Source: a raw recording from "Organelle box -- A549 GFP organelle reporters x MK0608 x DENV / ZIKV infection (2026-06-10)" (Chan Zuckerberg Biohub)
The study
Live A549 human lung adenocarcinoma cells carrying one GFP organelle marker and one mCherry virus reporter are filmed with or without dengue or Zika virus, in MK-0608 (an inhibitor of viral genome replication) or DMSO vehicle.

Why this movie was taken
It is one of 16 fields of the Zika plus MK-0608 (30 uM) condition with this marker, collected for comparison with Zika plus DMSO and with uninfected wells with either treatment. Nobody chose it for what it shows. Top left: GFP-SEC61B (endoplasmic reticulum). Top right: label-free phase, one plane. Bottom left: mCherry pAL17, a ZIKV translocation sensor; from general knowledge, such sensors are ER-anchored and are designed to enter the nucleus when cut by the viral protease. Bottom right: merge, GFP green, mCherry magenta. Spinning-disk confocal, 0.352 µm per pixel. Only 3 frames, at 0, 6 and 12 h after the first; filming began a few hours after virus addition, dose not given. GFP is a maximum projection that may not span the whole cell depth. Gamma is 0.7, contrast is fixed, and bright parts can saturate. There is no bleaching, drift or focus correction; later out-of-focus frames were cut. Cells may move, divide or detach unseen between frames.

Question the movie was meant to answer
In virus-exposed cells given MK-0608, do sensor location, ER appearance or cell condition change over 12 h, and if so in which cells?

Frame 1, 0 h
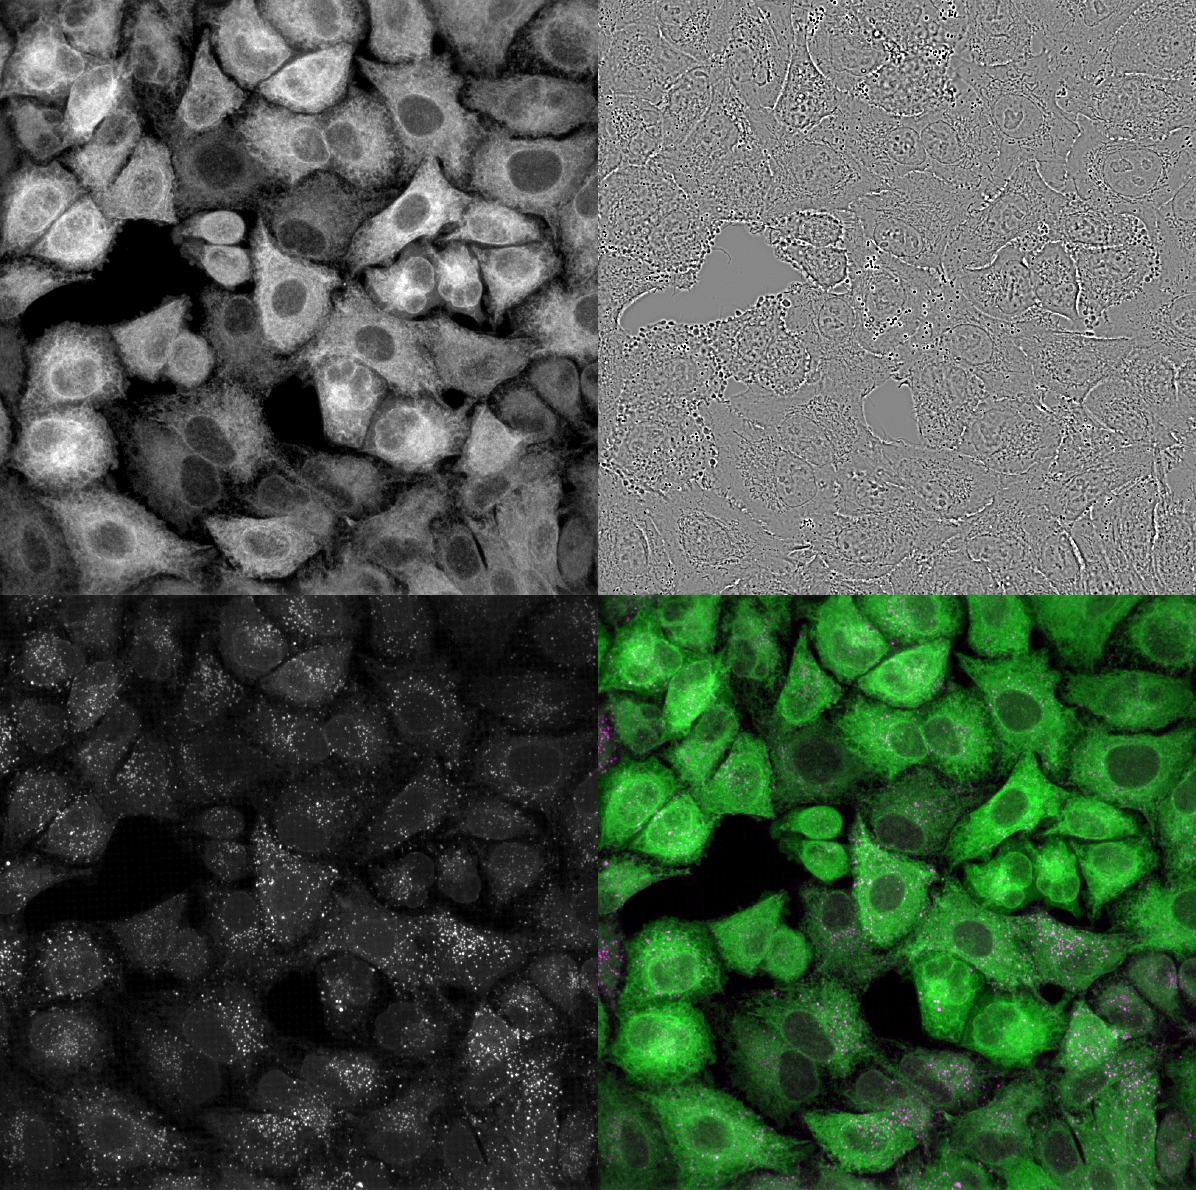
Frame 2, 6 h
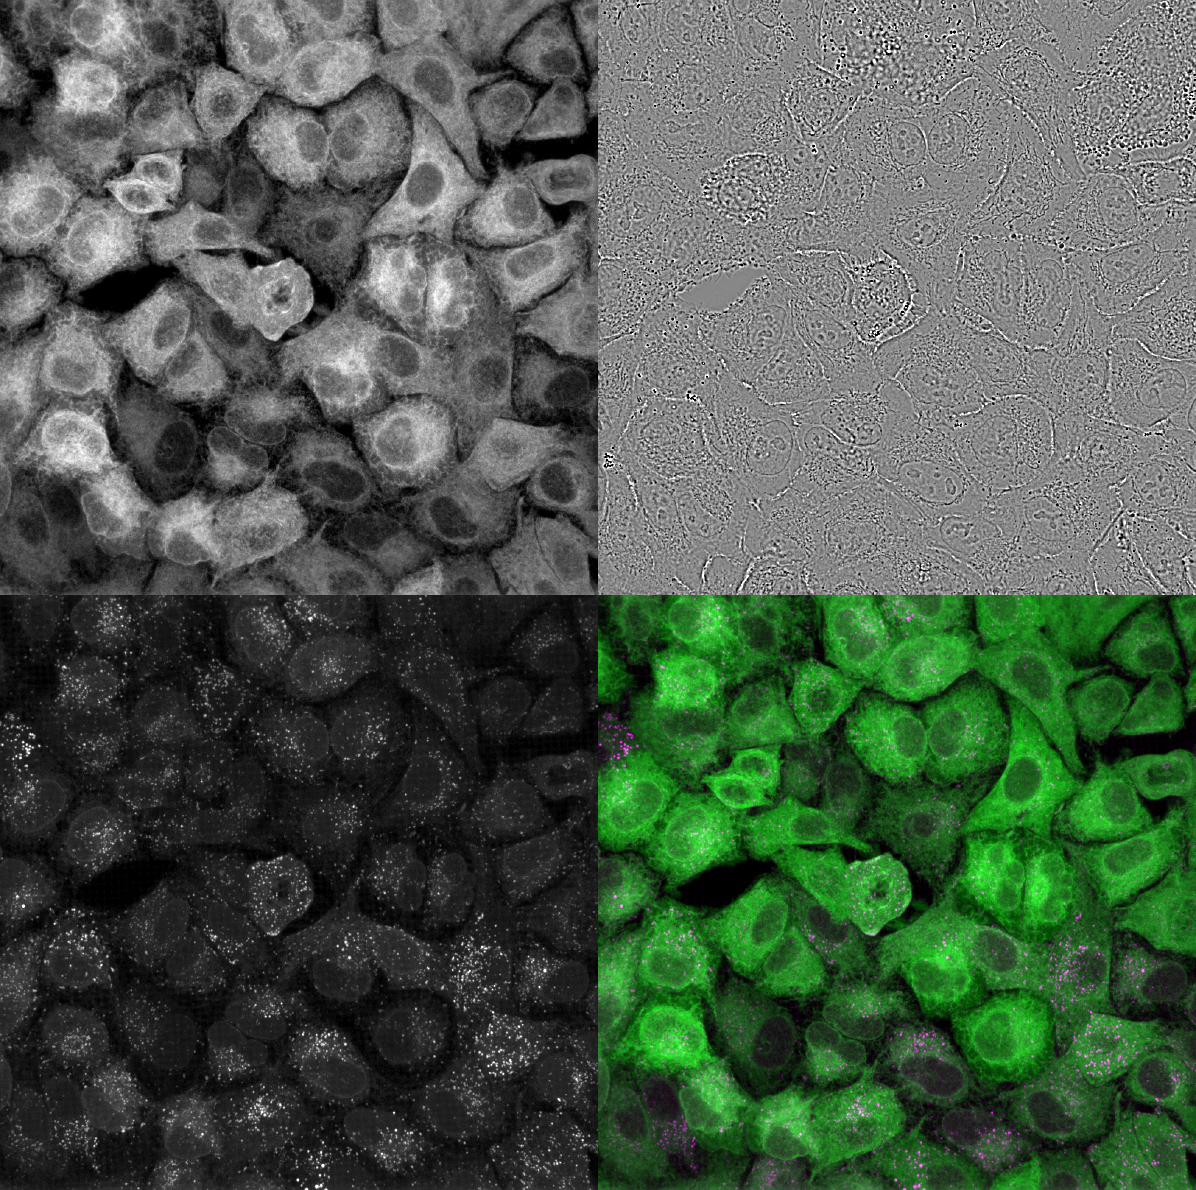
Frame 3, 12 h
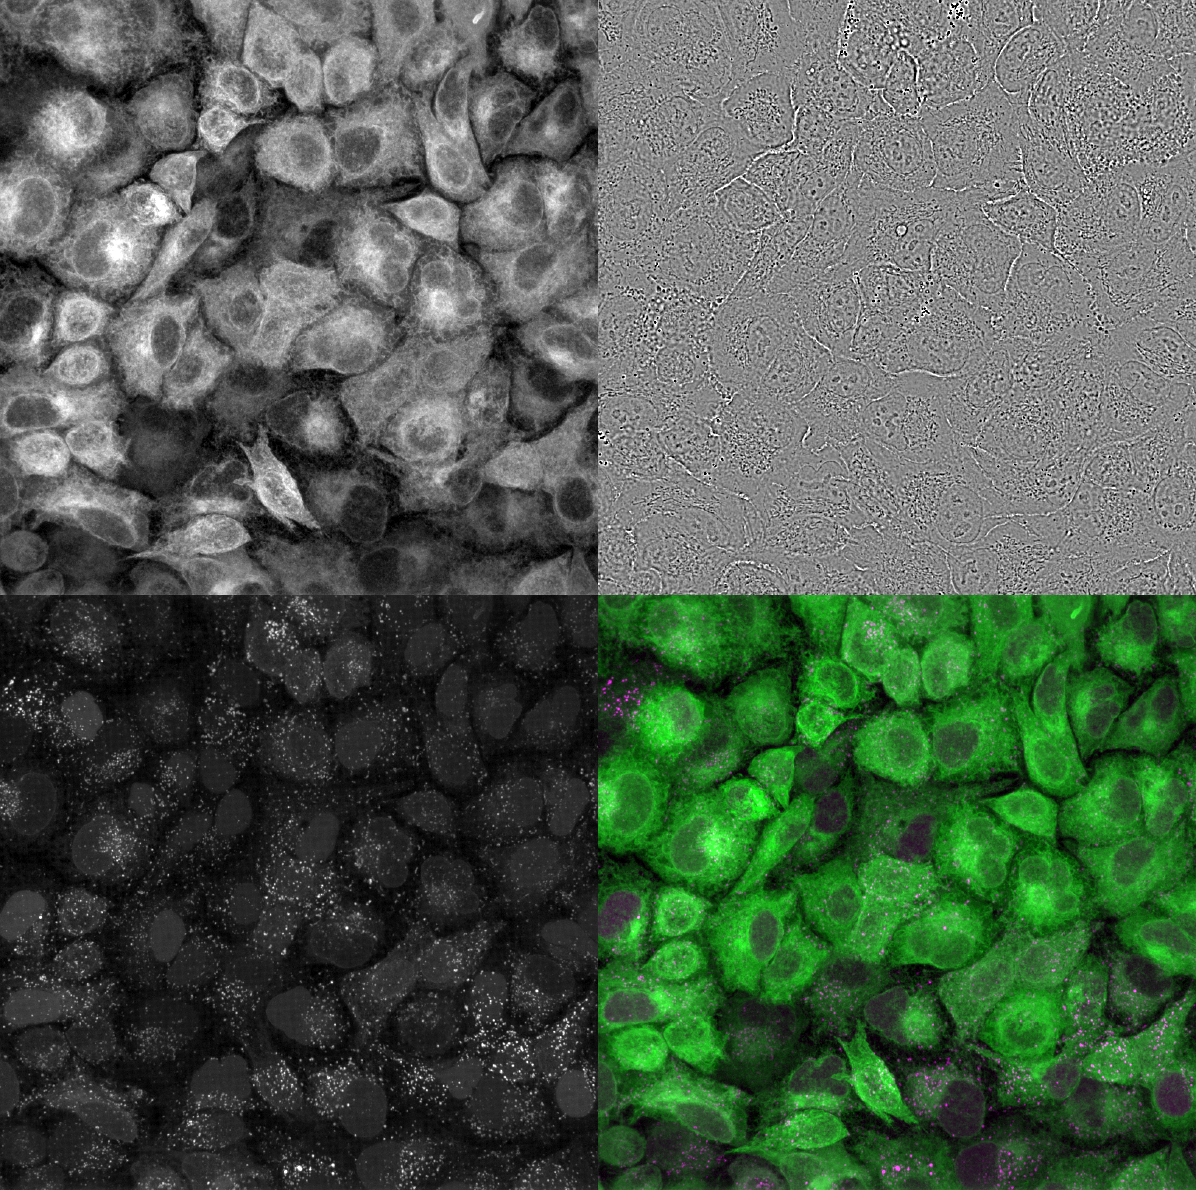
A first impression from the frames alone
Compact ER patches lie beside sensor-filled nuclei, some of which are indented, while RNA synthesis should be blocked. Seen: SEC61B is concentrated in a one-sided patch against the nucleus, even where the rest of the cell's ER is dim, so overall cell brightness does not easily explain it. Known: in Zika infection ER gathers next to the nucleus into replication compartments. Inference: patches under MK-0608 could mean that viral nonstructural proteins gather ER without much RNA copying, or that some copying escapes. The indentation suggests the patch presses on or settles in a nuclear concavity.

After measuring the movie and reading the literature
ER clumps in some drug-treated, Zika-exposed cells
In one well of Zika-exposed lung cells given the antiviral MK-0608, 11 of 59 cells at 12 h had a dense clump of endoplasmic reticulum beside the nucleus, against 14 of 27 without the drug and 0 of 54 uninfected cells, but in this field the clumps did not track the infection sensor, so their cause stays open.

Zika virus draws the endoplasmic reticulum into a compartment beside the nucleus. The question is whether this happens in cells given MK-0608, which should stop the virus copying its RNA, and whether it marks cells whose protease sensor has entered the nucleus.

The second part fails in this field. Patch cells and other cells have the same nuclear sensor excess (0.043 and 0.041, p=0.47); patches occur in 1 of 4 filled and 10 of 55 unfilled nuclei. The same measure finds the link without drug, 13 of 16 against 1 of 11. In a second drug-treated field at 18 h it is 4 of 14 against 5 of 38, with no significant difference in filling. Three named cells are brightly filled, but the 'clearest' one is near the field median.

The patches themselves are there. On a linear scale, several cells at 12 h have a dense SEC61B mass on one side of the nucleus, some with a concave nucleus. In shuffled GFP-only crops, scored semi-blind by one observer, compact patches appeared in 11 of 59 cells here, 14 of 27 Zika cells without drug, and 0 of 54 uninfected cells. A second set gave 3 of 48 in this field at 0 h, a rise that is not significant (p=0.08), and 0 of 38 more uninfected cells. An automatic count found the untreated infection but did not separate this field from uninfected ones at 12 h, so the difference rests on the visual scoring. Each condition is one well.

What makes the patches is untested. GFP is a maximum projection that may not cover the whole depth, without a volume marker, so cell thickness or ER above and below the nucleus could produce some of them; the uninfected zeros argue against this for all of them but do not exclude it. Some patches sit against lobed, unfilled nuclei of a kind present at 0 h, as ordinary ER around a centrosome might.

My best guess, about even, is weak or late infection escaping the drug. Bright patches in the neighbouring field at 18 h, several beside filled nuclei, favour it. Published potency is micromolar, though one assay saw antigen nearly abolished at 11 uM. Viral proteins gathering ER without RNA copying is established in expression systems, but nothing here measures RNA or viral protein.

The structure is known: Zika-infected cells compact their ER by 12 h, form one juxtanuclear compartment by 24 h and acquire bean-shaped nuclei. Whether the patch pushes the nucleus cannot be read from three frames. The record reports no result. What is left is modest: a rarer, similar-looking patch seen with the drug present. Staining for double-stranded RNA, NS3, Golgi and centrosome in full-depth stacks from replicate wells would separate escape, RNA-independent assembly and ordinary ER.

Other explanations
1. Ordinary centrosomal or Golgi-side ER, local thickness and crowding, especially in lobed-nucleus cells. About 30% as the main cause here. For: 3/48 already at 0 h beside unfilled nuclei; no link to filling; sensor puncta often cluster in the same zone; a maximum projection brightens thick places. Against: 0/92 uninfected cells by the same scoring, though well differences in GFP level, density and nuclear shape remain.
2. Viral proteins made from incoming genomes gather ER without RNA copying. About 12%. For: possible when the proteins are supplied by expression (PMC10754076, PMC6714791). Against: needs enough protein from input RNA alone; residual copying not excluded; no viral protein measured.
3. Drug effect on ER. Under 4%. Against: 0/50 in uninfected+MK-0608.
4. Saturation, gamma, display or focus alone. Under 4%. Patches survive linear scaling; little is saturated.
5. The patch indents the nucleus. Untested: three frames, no order or force information; lobed nuclei precede some patches.

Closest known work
Nearest: PMC8699624 (opened, passages). In Zika-infected SNB19 cells the ER is more compact at 12 h and forms one large compartment beside the nucleus by 24 h, with the nucleus 'typically distorted into a concave bean-like shape'. Same: patch, place, indentation, rough timing. Differs: no polymerase inhibitor, other cell line. Left as new: only that a rarer, similar-looking patch is seen with MK-0608 present, in living A549 cells.
PMC10754076 (opened): live imaging of perinuclear Zika ER compartments; NS1-5 or NS1-4B expression suffices, and lack of NS5 activity is cited as not affecting compartment formation. Differs: HeLa, expressed proteins, no MK-0608.
PMC13517270 (opened, passages): Zika NS3 alone makes a compartment-like structure at the nuclear edge, with weaker ER recruitment. Differs: transfection.
PMC6714791 (opened, passages): tick-borne encephalitis virus proteins remodel ER without RNA replication. Differs: other virus.
PMC11271582 (opened, passages): an NS4B inhibitor blocks dengue vesicle packets, studied partly in an expression system. Differs: other virus and drug class.
PMC4862633 (opened, passages): 7DMA, the same inhibitor by established naming, against Zika; no ER imaging.
Abstract only: PMC9640912 (dengue ER and protease-cleaved live reporter), PMC11915877 (Japanese encephalitis NS1 concentrates ER), PMC7708840 (Zika dense central ER).
No SEC61B patches under MK-0608 were found in my searches, which are not exhaustive.

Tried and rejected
Automatic nuclear segmentation: good for filled nuclei, poor for unfilled; not used. Automatic tophat counts: strictest cut-off over time, Zika+DMSO 23, 34, 44, 57; uninfected+DMSO 24, 13, 9, 8; uninfected+MK 21, 12, 13, 5; main 9, 4, 15; D4_9 13, 7, 6, 11; D4_4 20, 13, 12, 26. They find the DMSO effect, but do not separate main from uninfected at 12 h; they missed the clearest patch and marked many edges. Territory patch index: medians main 1.91, DMSO 2.91, uninfected 1.69 and 1.60; strongly tied to cell dimness (rho -0.73 in main), so contaminated by neighbours. Counts of filled nuclei by absolute threshold: above 0.14, DMSO 5, 7, 15, 21, main 0, 1, 0, but bright unfilled cells also count in uninfected fields. Median fill is higher in main (0.041) than uninfected (0.008, 0.011), but was already 0.026 at 0 h, so a well difference is possible. First unblinding run failed and was rerun with the same scores. Folders other6 and other10 were used only in automatic counts, since their identity is inferred. Not done: scoring D4_4, uninfected or DMSO fields at 18 h; tracking single cells across 6 h gaps.

